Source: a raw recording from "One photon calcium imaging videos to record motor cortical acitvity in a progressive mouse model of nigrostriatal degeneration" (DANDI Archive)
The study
MitoPark mice, which gradually lose nigrostriatal dopamine neurons, and control mice were recorded repeatedly at several ages. The authors ask how primary motor cortex (M1) activity and skilled movement change as striatal dopamine declines.

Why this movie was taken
It is one of many recordings in that collection and was not chosen for what it shows; it may be uneventful. It shows control (non-parkinsonian) mouse ncb2647 at the 14-week age point, freely moving in a reach-to-grasp session; reach times are not given. Excitatory M1 neurons opposite the dominant paw carry viral CaMKII-GCaMP6f, which brightens as calcium rises when a neuron fires; the cells are listed as layer 5 corticospinal. A head-mounted one-photon microscope views them from the side through a prism lens. Left: fluorescence with out-of-focus glow; any blood vessels look dark. Right: same field, local change from baseline (dF/F minus a 25 px blur, zeroed at each pixel's 25th percentile, -0.6% black to +7.8% white); field-wide changes are removed, and vessel edges can show with motion or width changes. Recorded at 20 Hz, 7 raw frames averaged per frame (0.35 s); the clip is 59.45 s of a longer recording. No motion or bleaching correction; scale unknown; view may be rotated or mirrored.

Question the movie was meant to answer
Which M1 cells change their calcium signal during the session, when and where in the field?

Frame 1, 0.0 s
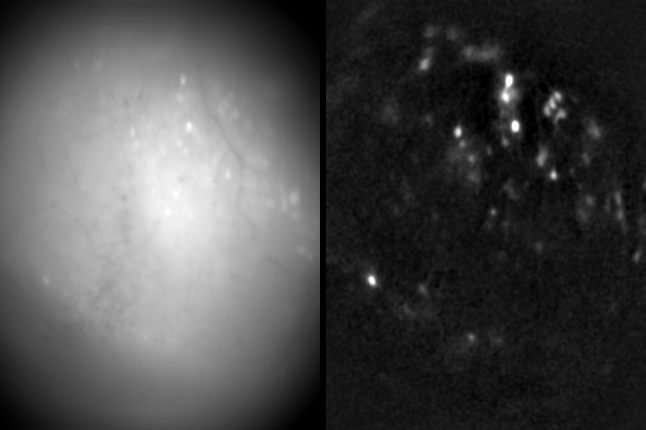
Excitatory neurons of primary motor cortex, listed as layer 5 corticospinal cells, are being watched while the mouse moves freely in a reach-to-grasp session. Such cells gather cortical and thalamic input along their dendrites and send motor commands to the spinal cord. When one fires, calcium enters through voltage-gated channels and GCaMP6f brightens; the sensor rises quickly and decays over hundreds of milliseconds, so each averaged frame shows recent bursts rather than single spikes. Dopamine can tune this output, directly and through basal ganglia loops; this control animal shows how the network works without the progressive dopamine loss of MitoPark mice.

At the start, activity is sparse and unevenly distributed. A few compact cells, including three in a loose column, a neighbour to one side and a distant isolated cell, are far above their own quiet baseline, so they have probably just fired bursts. Beyond the long curved vessel, a tight group of small spots is moderately active; these could be neighbouring somata or parts of dendrites. Fainter, blurred patches probably come from cells or neuropil out of focus. Most of the field is near baseline, which means silent, weakly active or poorly labelled cells. Without reach times, this activity cannot be tied to a movement.

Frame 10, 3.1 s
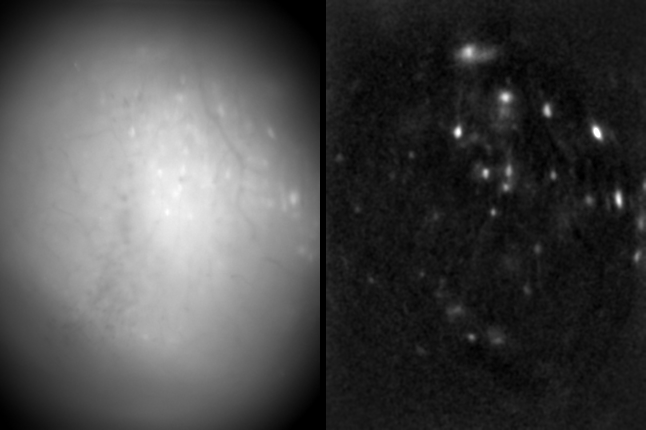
The active set of corticospinal neurons turns over within three seconds, with cells firing at different times rather than as one population burst. The top and bottom cells of the column fade over about two seconds, while the middle one dims and then rebounds, peaking near 2.1 s. The distant cell holds its signal for about a second before falling away. Those slow declines probably reflect continued or tapering firing plus calcium clearance, since one brief burst should fade sooner.

Just beyond the vessel, the cluster of small spots fades as an adjacent pair peaks near 1.0 s. Two cells farther beyond the vessel become strongly active by 2.1 s and stay so. The column's neighbour fades, then fires again at 3.1 s. These differing time courses at fixed positions favour calcium activity over tissue motion. Successive recruitment could accompany changing movement or posture, but one cell need not drive the next.

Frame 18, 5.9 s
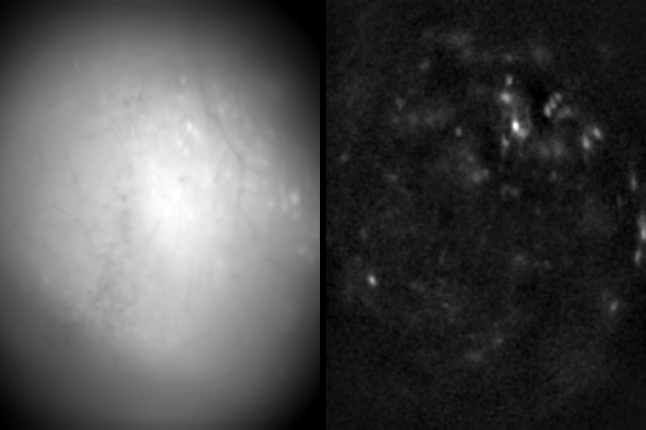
Corticospinal activity builds beyond the vessel and then swings back to much of the set that was active at the start. Just beyond the vessel, the lower cell of the pair that peaked at 1.0 s never fully quiets and is back at full strength by 3.5 s; an adjacent spot joins it by 3.8-4.2 s. The two stay high to about 5.2 s, then fade to a dimmer cluster. Holding for that long suggests repeated firing rather than one burst.

The two strongly active cells farther beyond the vessel decline: one is nearly gone by 5.9 s, while the other dims more slowly. Between 5.2 and 5.6 s the opening group starts to fire again: all three cells of the near-side column rise together and the distant isolated cell returns with them. The lowest cell of the column becomes the brightest by 5.9 s and also stands out in the raw fluorescence.

Reuse of one set after about five seconds suggests a shared input that came back, perhaps with a repeated movement, rather than cells firing at random. Spots this close could still include dendrites of one cell, and the broader haze at 5.9 s probably comes from neuropil or out-of-focus cells.

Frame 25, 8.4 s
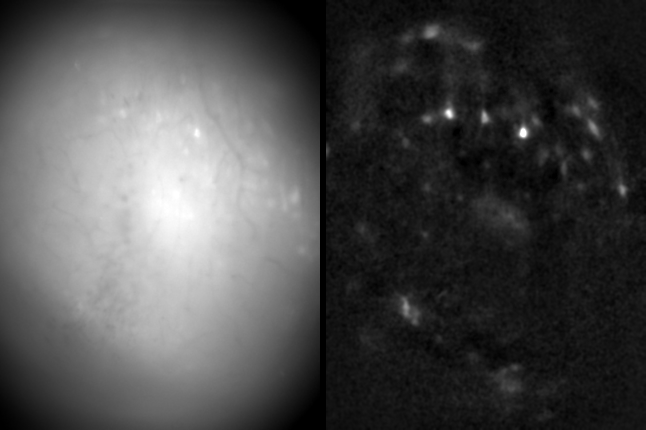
One corticospinal neuron now dominates the field with a sustained calcium rise, probably repeated firing. It lies immediately beside the cell that was brightest at 5.9 s, jumps up by 6.3 s and stays in place through 8.4 s, while that first cell fades by 7.0 s. GCaMP6f decay after one brief burst would not last two seconds. Parallel streaks above the active soma are strongest around 6.3-7.0 s and fade before it does; they could be active apical dendrites, since the prism gives a side view, but blurred neighbours or scattered light are also possible.

Beyond the vessel, the small cluster quiets. Two more near-side cells then join, one visible at 8.0 s and strong at 8.4 s, the other appearing at 8.4 s, so the active set widens across that side. Vessel-edge streaks at 7.7 s indicate tissue motion, perhaps as the mouse moved, so the new patches near the field's edges and the diffuse central glow are weaker evidence of firing.

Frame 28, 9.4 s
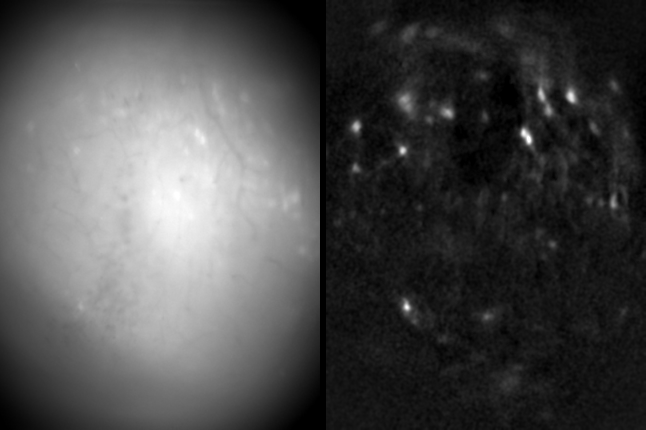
Corticospinal activity shifts from a lasting focus toward a broader, nearly simultaneous recruitment. The dominant neuron remains active but is tapering, its raw signal at 9.4 s about half its 7.0 s peak, as an adjoining spot on the vessel side rises sharply to match it. That spot is either a close neighbour or part of the same neuron; it is not the cell that peaked at 5.9 s, which lay on the opposite side. In the same step, a pair of spots and another cell just beyond the vessel rise abruptly and show in the raw fluorescence. The pair is the one that fired together at 1.0 s. Far across the near side, one cell fires from 8.7 s and stays active; another is bright by 9.4 s.

Meanwhile, the two near-side cells recruited around 8.4 s dim, and one beyond the vessel peaks near 8.7 s and then fades. The patch near the opposite edge sharpens into a compact, persistent spot, making firing more likely there than first thought. The central haze is gone by 8.7 s.

The tissue shifts slightly as these cells rise, but a slightly larger shift at 7.7 s left the cells beyond the vessel quiet. Shared input during a movement is therefore a better explanation for the aligned onsets than displacement.

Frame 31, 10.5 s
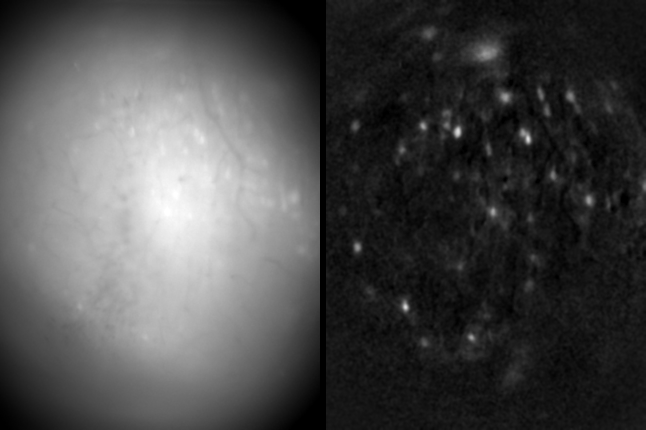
Corticospinal activity disperses as the group recruited at 9.4 s winds down and a scattered set of other neurons takes over. The dominant focus and the cells just beyond the vessel stay strong through 9.8 s, then dim together over the next two frames. That gradual parallel decline fits a shared drop in firing followed by calcium clearance. A short tail from one vessel-side cell, clearest at 9.8-10.1 s, could be its dendrite or an elongated neighbour.

Recruitment is staggered. A cell farther beyond the vessel rises from 9.8 s and is strong by 10.1 s, when another appears at the far near-side edge and a small near-side cluster forms. By 10.5 s, one member of that cluster brightens sharply as cells near the centre and toward the opposite edge join; several also show in the raw fluorescence. The blurred patch growing near the margin is probably out-of-focus cells. Fine vessel streaks at 10.5 s suggest motion, so the faintest newcomers are uncertain. A changing movement could engage this different set.

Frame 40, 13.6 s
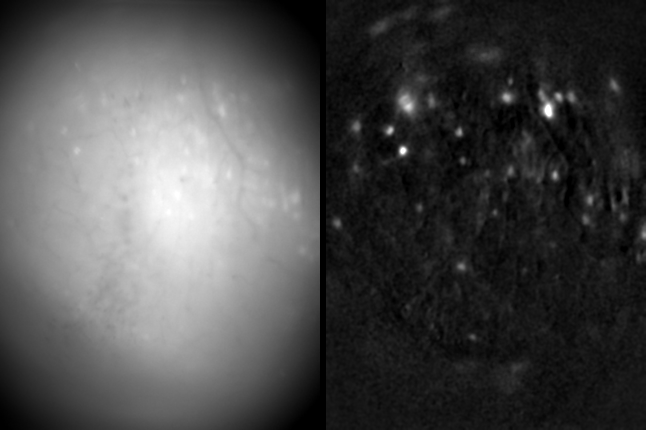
Corticospinal activity moves from a central chain of cells to two separated groups, one beside the vessel and one on the far near side. By 11.2 s an upper neuron, a central neuron with a dimmer neighbour, and a lower one have brightened. The central cell then declines steadily, while the upper and lower cells stay active to about 12.6 s before dimming. Plateaus of more than a second suggest repeated firing, whereas the central decline fits tapering firing plus calcium clearance. A faint process rising from the lower cell at 11.2 s may be its dendrite.

Beside the vessel, one cell climbs from 11.5 s, a neighbour joins by 12.6 s, and the first is brightest at 13.6 s. On the far near side, a compact cell fires strongly from 13.3 s and a broader patch, perhaps several cells, appears at 13.6 s; both show in the raw fluorescence. This staggered handover could follow changing movement input. Vessel-edge streaks at 13.6 s suggest motion, making the streaky central haze weak evidence of firing.

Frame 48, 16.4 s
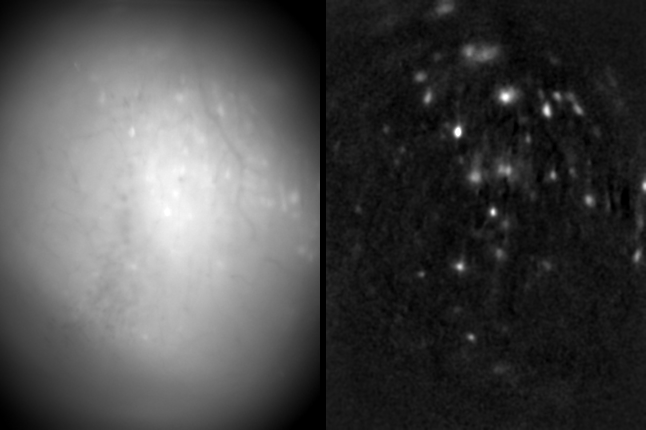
Corticospinal neurons rerun two groups that were active a few seconds earlier: first the set recruited at 9.4 s, then the central chain from 11.2 s. By 14.0 s the leading vessel-side cell is joined by its adjoining spot and by the other cell beyond the vessel that fired with it at 9.4 s. Their near-side partner follows at 14.7-15.0 s, when a cell farther beyond the vessel also peaks, as it did just after the 9.4 s event. The compact far near-side cell, another member of the 9.4 s set, holds to about 15.0 s and then fades; a thin line beside it at 14.0-14.7 s may be an active neurite. An upper near-side cell outside that set is intense from 14.3 to 15.0 s. The vessel-side group stays active for more than two seconds as it dims, which suggests repeated firing.

Three close near-side spots appear together at 15.0 s, but only one intensifies and stays strong to 16.4 s, so it is probably a separately driven cell. One of the others sits at the head of a long thin process, probably its neurite. From 15.4 s the upper neuron and the two lower ones of the earlier chain return, strong by 15.7 s.

The same two groups following each other twice is what recurring input, perhaps from a repeated movement, would produce. The central haze now resolves into persistent spots, making some firing there likelier than I judged at 13.6 s.

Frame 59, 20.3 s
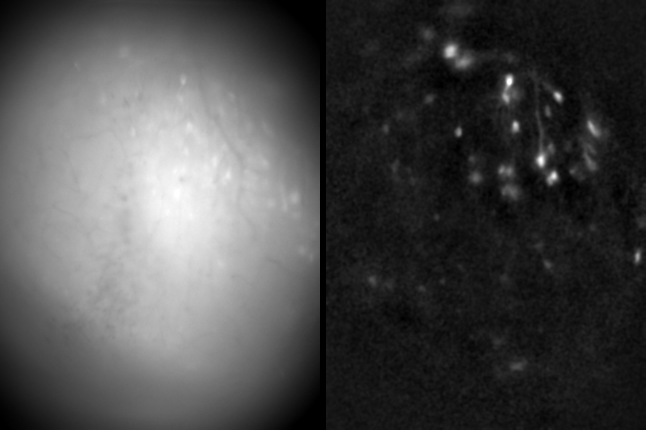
Corticospinal activity hands over from an upper central neuron to cells along the vessel, and single-cell architecture now becomes visible. The upper neuron peaks at 17.1 s and fades steadily to 19.6 s, as expected if firing tapers while calcium clears. Just beyond the vessel, a cell stays active to about 18.2 s, with a thin strand linking it to a spot below that brightens at 17.1 s: two cells, or a soma and its own dendrite. A lower near-side cell fires strongly from 18.9 s as a central pair sharpens. A pair near the upper margin flares by 19.6 s and stays active.

By 20.3 s, a newly active soma beside that lower cell has a long, straight process, probably its apical dendrite filled with calcium as backpropagating spikes or dendritic spikes open voltage-gated channels. Part of it lies near the vessel, but its continuity with the soma argues against a motion artefact. A far near-side cell at 18.9 s briefly shows a process running the opposite way, perhaps a basal dendrite or axon.

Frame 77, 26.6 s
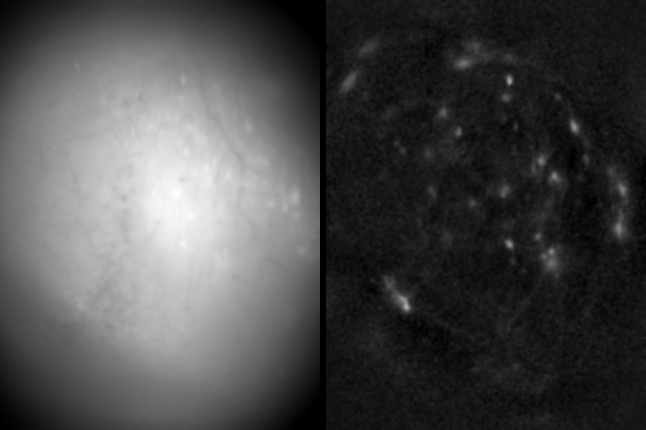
The corticospinal neuron with the long process fires again, and the recurrence strengthens the case that this is its apical dendrite. Soma and process dim by 21.3 s, then light up together along the same path at 24.5 s. By 25.5 s the process is nearly gone while the soma stays bright, and the raw fluorescence shows the same lag. In other layer 5 neurons, calcium handling and indicator decay differ between soma and dendrite, and many somatic events weaken along the apical dendrite (PMC6974354). Faster clearance in a thin process would fit, though a weak signal could also simply drop below detection.

Around it, its lower neighbour is strongest at 22.8-23.8 s, with a compact near-side cell joining at 23.4 s, so adjacent cells are not locked together. The upper pair is strongest at 24.5 s, and a vessel-side cell peaks at 25.5 s with a strand running to the next spot. A lower central neuron first fires at 24.8-25.5 s with a process below its soma.

By 26.6 s the upper cells have dimmed, while that lower neuron dips and starts to rise again, also in the raw fluorescence. Signal also appears beyond the vessel and at the opposite margin. The elongated margin signals, one beside a dark band, may partly reflect tissue motion, which was large at 26.2 s.

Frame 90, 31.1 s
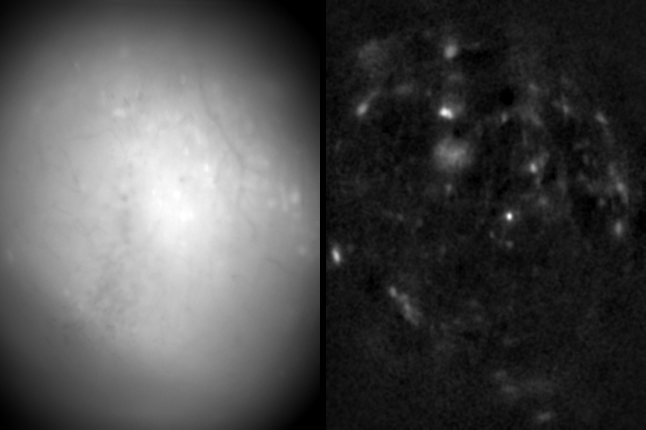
Corticospinal activity passes from a lower central neuron to a staggered set nearer the upper central region. The lower cell jumps by 27.3 s and stays intense to 28.7 s, probably through repeated firing, then fades by 29.7 s. A short process below its soma is clearest at 27.3-28.0 s and disappears first, the same order seen earlier in the cell with the long process. The far near-side cell at the opposite margin, active since 26.6 s, flares again at 28.3-28.7 s after the tissue has settled, so its signal is now better read as firing. A cell beyond the vessel flares at 28.7 s and is much weaker a second later, as a briefer burst would be.

A vessel-side cell then peaks at 30.4 s, and a compact neuron just above the former lower focus is bright by 31.1 s; both spots remain visible, so tissue shift did not create it. An upper near-side cell active at 28.3 s returns strongly at 31.1 s, also in the raw fluorescence. The round glow below it, present since 27.3 s, is probably out-of-focus cells or neuropil.

The round dark spots that open up here sit on neurons that were often active until about 26 s, including the upper central neuron and the lower vessel-side one. Their raw signal has dropped too, so they have probably fallen quiet, below the baseline set by their earlier activity.

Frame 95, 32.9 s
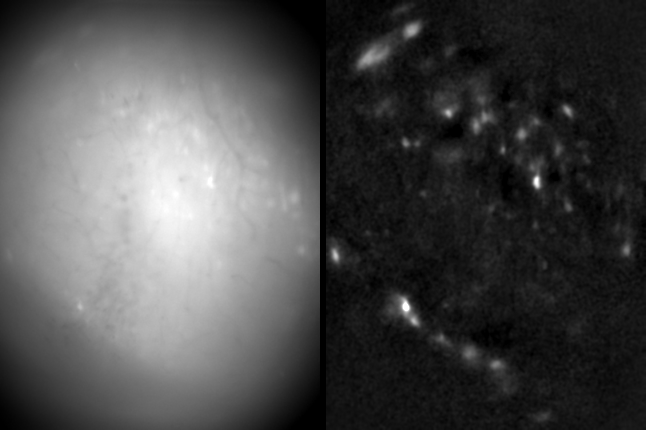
Corticospinal activity spreads from the upper near-side neuron to three separate places, and each follows its own time course. That neuron is strongest around 31.5-32.2 s and then declines gradually, while the compact central cell fades by 32.2 s; both fit tapering firing plus calcium clearance. A neighbouring pair starts up beside the upper neuron, one spot by 31.8 s and the other by 32.2 s. Near the vessel, a cell climbs from 32.2 s to its brightest at 32.9 s.

The far near-side cell that flared at 28.7 s had almost faded; it fires again from 31.8 s and more strongly, peaking near 32.5 s, probably through repeated firing. Like the vessel-side cell, it also stands out in the raw fluorescence. From it, a beaded line fills in by 32.9 s. This could be a row of cells or one long neurite, but beads appear first at a distance from the soma, so a signal simply spreading outward is unlikely.

A small spot to one side of the upper neuron briefly shows a thin process at 32.2 s, perhaps its dendrite. Broad elongated patches at the upper margin, growing from 32.2 s, are probably out-of-focus cells, since the tissue is nearly still here.

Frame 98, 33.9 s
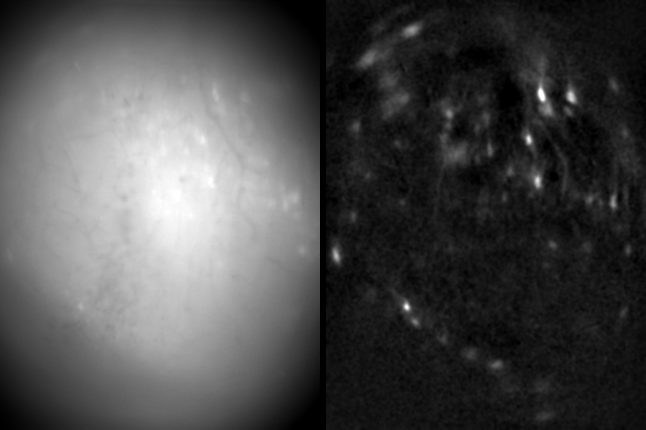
Corticospinal activity jumps to a small group along the upper vessel while the groups active at 32.9 s wind down. Two cells beyond the vessel go from near baseline to intense within one 0.35 s step at 33.9 s, and a near-side cell brightens sharply with them. The same three rose together at 9.4 s and again at about 14-15 s, so this looks like a co-active group returning, perhaps through shared input during a repeated movement. The first two also show in the raw fluorescence. One rises beside a spot that stays in place and dims, so it is a separate cell or compartment rather than a displaced spot.

The vessel-side neuron and the far near-side cell fade gradually, as tapering firing plus calcium clearance would produce. The beaded line weakens along with the latter but keeps its separate beads, so row or neurite remains unresolved. A thin strand above the vessel-side neuron, visible from 33.6 s, could be its dendrite.

Curved streaks tracing the vessel mark a small tissue shift, as at 9.4 and 14 s. Comparable or larger shifts at 7.7 and 26.2 s left the two cells beyond the vessel dark, so displacement alone does not explain their signal; the shift may instead accompany the movement that drives them.

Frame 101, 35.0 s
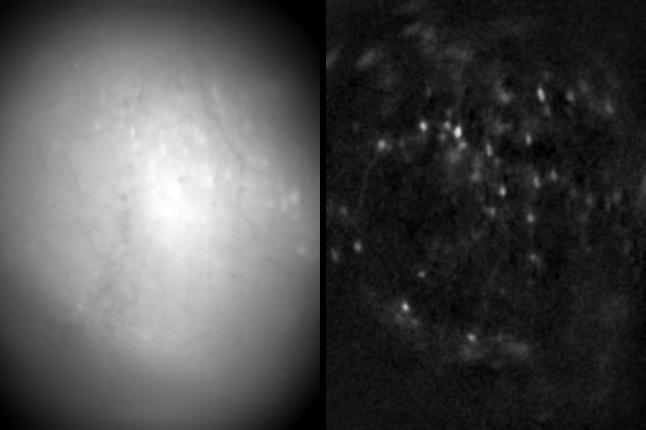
Corticospinal activity spreads from the upper-vessel group into a dispersed set of near-side and central cells. The two cells beyond the vessel stay intense through 34.3 s, then one dims faster than the other. They hold their positions while the vessel-edge streaks fade, so firing now looks more likely than a motion artefact. Their near-side partner and the vessel-side neuron decline gradually, as tapering firing and calcium clearance would produce.

In the upper central region, one spot brightens at 34.3 s with a long thin process, probably its dendrite, which vanishes by 34.6 s while the spot remains. Close neighbours then appear, and a different one dominates by 35.0 s, also in the raw fluorescence; this shift favours several cells with separate firing. Farther to the near side, another cell shows a thin process at 35.0 s, as small central spots become active.

The beaded line fades, and a new spot brightens near it without the other beads, slightly favouring separate cells over one neurite. Changing movement input could drive this wider recruitment.

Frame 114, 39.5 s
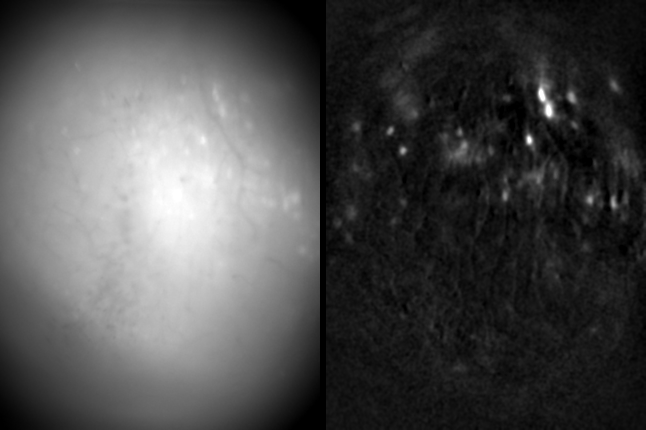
Corticospinal activity contracts from the dispersed set to a few central cells, then returns to the upper vessel. The dominant upper neuron dims as a lower neighbour peaks at 35.3-35.7 s, then fires strongly again from 36.4 s and declines after 37.8 s. That alternation supports separate cells; a thin upward process visible with the rebound is probably its dendrite. A vessel-side cell fires alongside it and fades by 38.1 s, while two rounder, softer spots above last longer, probably somata slightly out of focus.

By 38.8 s the central cells and the far near-side margin quiet as spots emerge along the vessel. At 39.5 s two adjoining cells beyond the vessel and a near-side one are intense, also in the raw fluorescence. The upper cell and the near-side one belong to the trio from 33.9 s. The third is different: the adjoining cell that shared the 14 s event is now strong, while the trio's other member beyond the vessel is only moderately active. The group therefore recurs with a variable share from each member, as partly shared input during similar but unequal movements might produce.

Widespread streaks from 38.8 s mark the largest tissue shift so far, which could fit movement but makes the fainter central and vessel-side signals uncertain.

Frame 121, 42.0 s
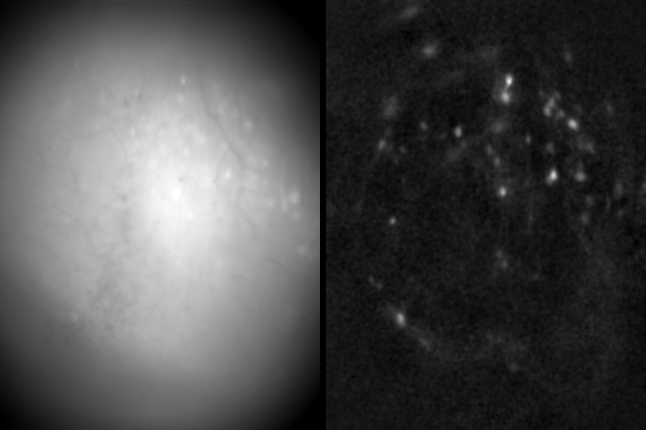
Corticospinal activity hands over from the upper-vessel group to a largely different set. The three strong cells stay intense at 39.9 s as the motion streaks fade, then dim together and are down to about a third or less of their peak by 41.3 s. Their parallel decline strengthens the case for a co-active group with shared input, and makes motion an unlikely source of the signal.

Replacement is staggered. A vessel-side cell rises by 40.6 s and remains active through 42.0 s, probably by repeated firing, while a neighbour present by 41.3 s fades sooner. By 41.3 s a tight cluster beyond the vessel is also active; it winds down as an adjacent cell brightens at 42.0 s. Of an upper near-side pair, one spot peaks at 41.6 s and the other strengthens as it dims, suggesting separately driven cells.

At 42.0 s a central cell joins, and a far near-side cell flares abruptly along a faint line, either its neurite or neighbouring cells. Changing movement input could drive this turnover.

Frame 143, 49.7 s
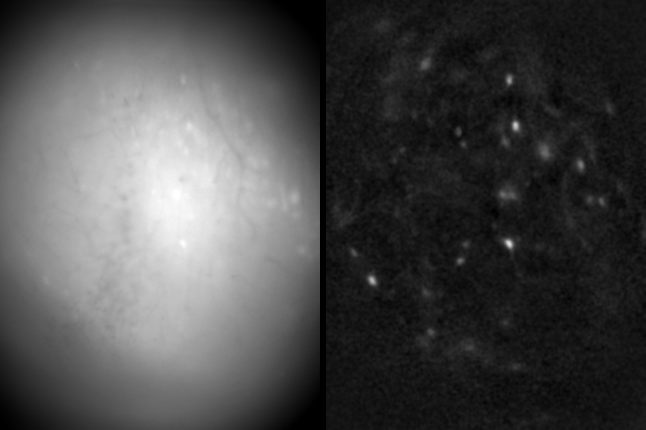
Corticospinal activity cycles through local groups rather than one sustained population, and several cells fire more than once. In a close near-side pair, the upper spot peaks at 43.0 s, the lower one dominates from 43.4 s with a thin process, probably its dendrite, and the upper one leads again by 46.2 and 48.3 s. This alternation supports two separately driven cells. At 44.1-44.8 s the upper near-side neuron fires strongly above a beaded strand, together with two cells below it and the far near-side cell. In the same step the vessel-side neuron with the long process fires a third time, soma and process lighting along the path seen at 20.3 and 24.5 s, which makes an apical dendrite still more likely. The upper neuron then weakens and fires again at 47.9-48.3 s with only a short tail. Its strand may be dendrite, recruited along its length only in the stronger event, or a row of neighbouring cells.

Between these events the two adjoining upper-vessel cells from 39.5 s flare together at 45.5 s, also in the raw fluorescence. Their near-side partner stays quiet, so the group's membership varies. Activity then subsides to mostly dim spots and haze by 47.2 s. At 49.3-49.7 s the lower central neuron that fired near 28 s is strong again, with its thin process below. A far near-side cell bright at 44.1 s returns too. Recurring movement input could re-engage such cells.

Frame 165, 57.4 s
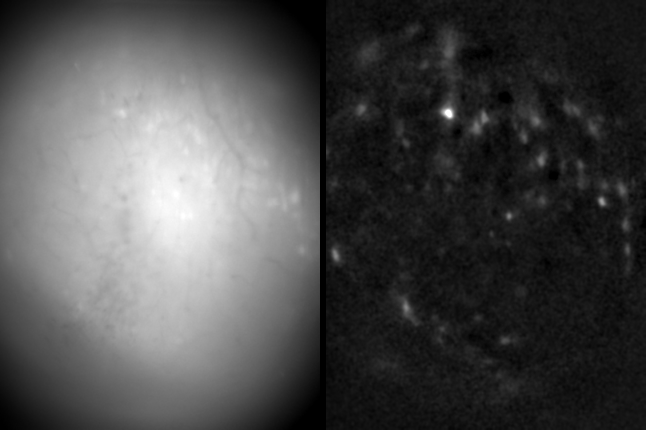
Corticospinal groups return one after another, and from about 55 s the field begins to rerun an ordered sequence already seen at about 29-32 s. First the two adjoining upper-vessel cells fire again at 50.4-50.8 s. With them, a near-side neuron lights up with a long straight process running down from its soma, the same cell and path seen at 34.3 s. A tight central cluster follows at 51.1-51.4 s. By 52.1 s the pair active at 49.7 s is intense with a close companion and the far near-side cell, all in the raw fluorescence; this quartet also fired together at 44.4-44.8 s. A strand running from the upper cell toward the companion may be dendritic.

The members then drop out at different rates: the upper cell dims from about 53.5 s, and by 53.9 s a neighbour just below the middle cell, the neuron that dominated near 7 s, becomes the brightest while the middle cell's spot stays in place. That favours separate sources over displacement.

From 54.9 s a margin cell, a far near-side cell and then an upper near-side neuron, dominant at 57.0-57.4 s under a broad streak that could be out-of-focus apical dendrite, come up in an order resembling that near 29-32 s. Round dark spots reappear over the same neurons as before, so those cells are probably quiet again. The beaded line beyond the vessel remains uncertain. An input sequence repeating with a movement could drive this rerun; no movement record is available to test it.

